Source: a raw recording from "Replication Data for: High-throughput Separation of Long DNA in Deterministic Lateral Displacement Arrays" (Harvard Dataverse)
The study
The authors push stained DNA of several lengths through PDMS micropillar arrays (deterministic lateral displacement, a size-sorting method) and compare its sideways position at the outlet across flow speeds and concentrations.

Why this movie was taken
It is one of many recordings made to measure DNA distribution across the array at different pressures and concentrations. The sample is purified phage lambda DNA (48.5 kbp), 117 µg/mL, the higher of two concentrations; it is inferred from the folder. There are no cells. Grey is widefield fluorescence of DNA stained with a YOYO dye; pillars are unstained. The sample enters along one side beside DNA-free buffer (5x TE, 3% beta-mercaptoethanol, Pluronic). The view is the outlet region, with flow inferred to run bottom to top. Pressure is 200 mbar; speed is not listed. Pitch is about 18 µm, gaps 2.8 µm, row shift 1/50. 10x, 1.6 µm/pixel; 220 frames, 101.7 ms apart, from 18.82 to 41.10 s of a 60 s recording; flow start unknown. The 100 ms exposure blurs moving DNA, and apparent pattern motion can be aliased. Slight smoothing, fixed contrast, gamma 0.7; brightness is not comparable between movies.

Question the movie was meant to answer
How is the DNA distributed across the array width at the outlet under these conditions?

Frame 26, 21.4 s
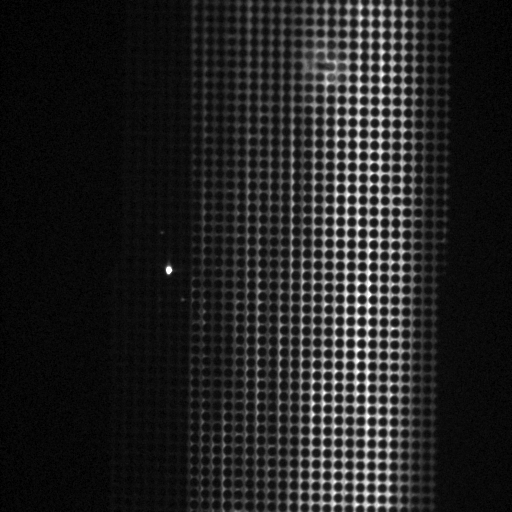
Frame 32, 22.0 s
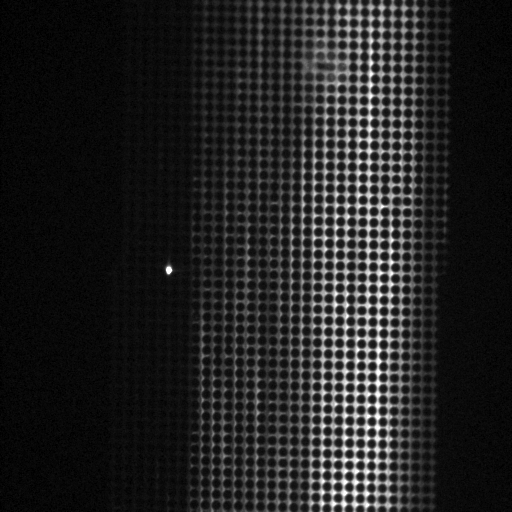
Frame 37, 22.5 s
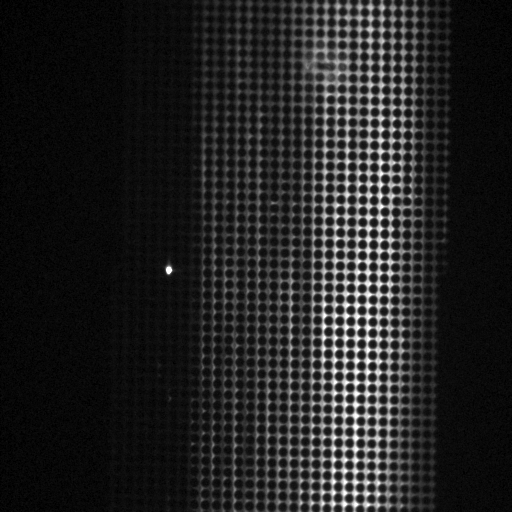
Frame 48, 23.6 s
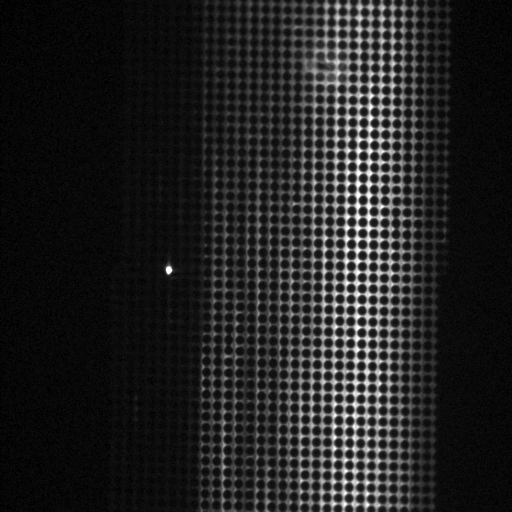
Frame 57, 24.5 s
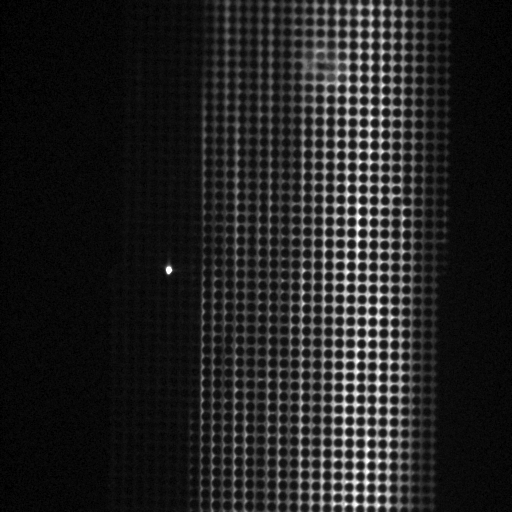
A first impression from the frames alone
One DNA sample appears to travel in two modes: shoulder streaks keep their column while border DNA slips back a column. Seen: narrow shoulder streaks advance toward the outlet within a single pillar column, as bumped objects would. Stray DNA at the border slows, slides between pillars and joins the next column toward the DNA stream (about 21.5, 28.5-29.5, 32.7 and 38-40 s), as zigzagging objects would. Known: for this geometry the rigid-sphere critical size is below the resting lambda coil, and lambda relaxes over roughly a tenth of a second. Inference: at 0.7-0.8 mm/s a molecule passes about 40 pillars per second, so it should not fully relax between pillars. Mode may then depend on the molecule's stretch history, or on whether neighbouring coils crowd it. DNA at the dilute border zigzags and DNA in the shoulder does not, so local concentration may itself select the mode.

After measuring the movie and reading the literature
Border DNA slips; local crowding not shown responsible
In one movie, DNA at the edge of the stream does step back one pillar column toward the stream more often than DNA in the neighbouring shoulder, but isolated molecules and the dense core do not fit a simple rule that dilution causes the step, and position along the array matters too.

Two limits come first. Stretch before a slip cannot be measured at 10x with 100 ms exposure, and no dilute movie at the same pressure was available. The cause of a slip is therefore untested.

In this array a molecule is either bumped along a leaning column or slips back one column about every fifty rows. The lattice fit gives about 1/46 between channel and columns, with flow up the image, so a slip is a move right, toward the DNA stream. The first reader had the direction right.

The behaviours are real in this one movie. Shoulder DNA mostly keeps its column: stay weights are 0.60-0.89 in 9 of 9 lanes. DNA in border lane -2 loses its own column over 38 rows and reappears one column right (correlation 0.19 versus 0.43). Slip-right weight passes its null in 4 of 4 border lanes and 4 of 9 shoulder lanes, the leftward control in 1 of 22. So the border does slip more than the shoulder, but the shoulder is not slip-free.

Dilution as the cause does not hold up. Slip-right weight also passes its null in 6 of 6 core lanes, where DNA is densest, though haze adds doubt. Among the most isolated molecules, lanes -6 to -4, about 12 of 16 keep their column by eye; an automatic count is weaker, 12 entering and 7 leaving. Lane -3 goes the other way, nearly all of about 7 slipping, beside a stuck aggregate. Some measures do favour the reader: dim moments show more transverse activity per brightness in 6 of 9 lane groups, with a bias from background. I therefore keep local concentration at about 0.12.

Position along the array matters as well. Transverse activity per signal is 1.6-2.7 times higher at rows 24-40 than at rows 6-15 in 6 of 6 lane groups from -2 to 9, but not in lane -3 or lanes 10-15. Focus does not explain it. Both walls step near row 23, but activity stays high well before the step. A bridge pause is an imperfect marker: one paused molecule stayed in its column. At 50 mbar the pattern is weak.

Processing: gamma was undone, and the excerpt and smoothing cannot create lane-to-lane transfer. Motion blur could merge neighbouring molecules, and the short view hides the period.

The source paper reports average displacement, not column switching. Mixed motion and wall effects are known for DLD. Verdict: slipping confirmed, concentration-selected mode not supported, ordinary mixed transport most likely.

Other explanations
(1) Local concentration selects the mode (reader), about 0.12. For: border slip weight exceeds shoulder; activity per signal falls from 0.105 (lane -1) to 0.044 (lanes 7-9) and 0.033 (lanes 13-15); within lanes, dim moments have more activity per signal than bright ones in 6 of 9 lane groups, most clearly lane 0 (0.138 vs 0.066) and lanes 1-3 (0.085 vs 0.066), though unremoved background and rectified noise bias this ratio. Against: 3 of 9 groups are the other way (lane -2 0.061 vs 0.074; lane -1 and lanes 4-6 about equal); isolated lanes -6 to -4 mostly keep lane; the densest lanes have high slip weight; dilute DNA at 10 mbar is displaced furthest (centroid 0.64 vs 0.38 at 50 mbar high concentration; pressures differ).
(2) Stretch history: about 0.2 as a contributor, untestable here. The paper's relaxation time is about 1 s, longer than the reader's.
(3) Aggregate at lane -3, row 23: about 0.3 for lane -3 slips only.
(4) Length polydispersity (shorter fragments slip): about 0.3 as contributor, untestable.
(5) Aliasing, haze, focus: aliasing and focus unlikely (continuous fronts, uniform contrast). Haze could inflate the core's neighbour weights, though the left control does not exceed its null there.

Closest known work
Nearest: PMC9611613 (opened): same data; concentration and speed effects on average displacement. Left as new: only lane-resolved switching and its row dependence in one movie. PMC7770818 (opened at passages): review of intermediate/altered zigzag modes from anisotropic permeability in DLD; same kind of mixed motion, rigid particles; it cites Kim 2017 and Kulrattanarak 2011, which I did not open. PMC11506467 (opened at passages): walls disturb streamlines and local critical size; cells. PMC10603618 (opened at passages): lambda relaxation 1.43 s, viscoelastic waves in pillar arrays. PMC5827740 (abstract only): viscoelastic fluid shifts DLD critical size.

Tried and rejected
Automatic single-molecule linking (fragmented); peak counts at 50 mbar (mostly zero) and 50 mbar regression (several nulls above 1); five-source regression (wide nulls); brightness integrals along lanes (confounded by speed: ratio 0.41 lane -1, 0.56-0.77 lanes 1-9); 10 mbar kymographs (lattice drift); first script failed on import. 'Slow before slipping' withdrawn.

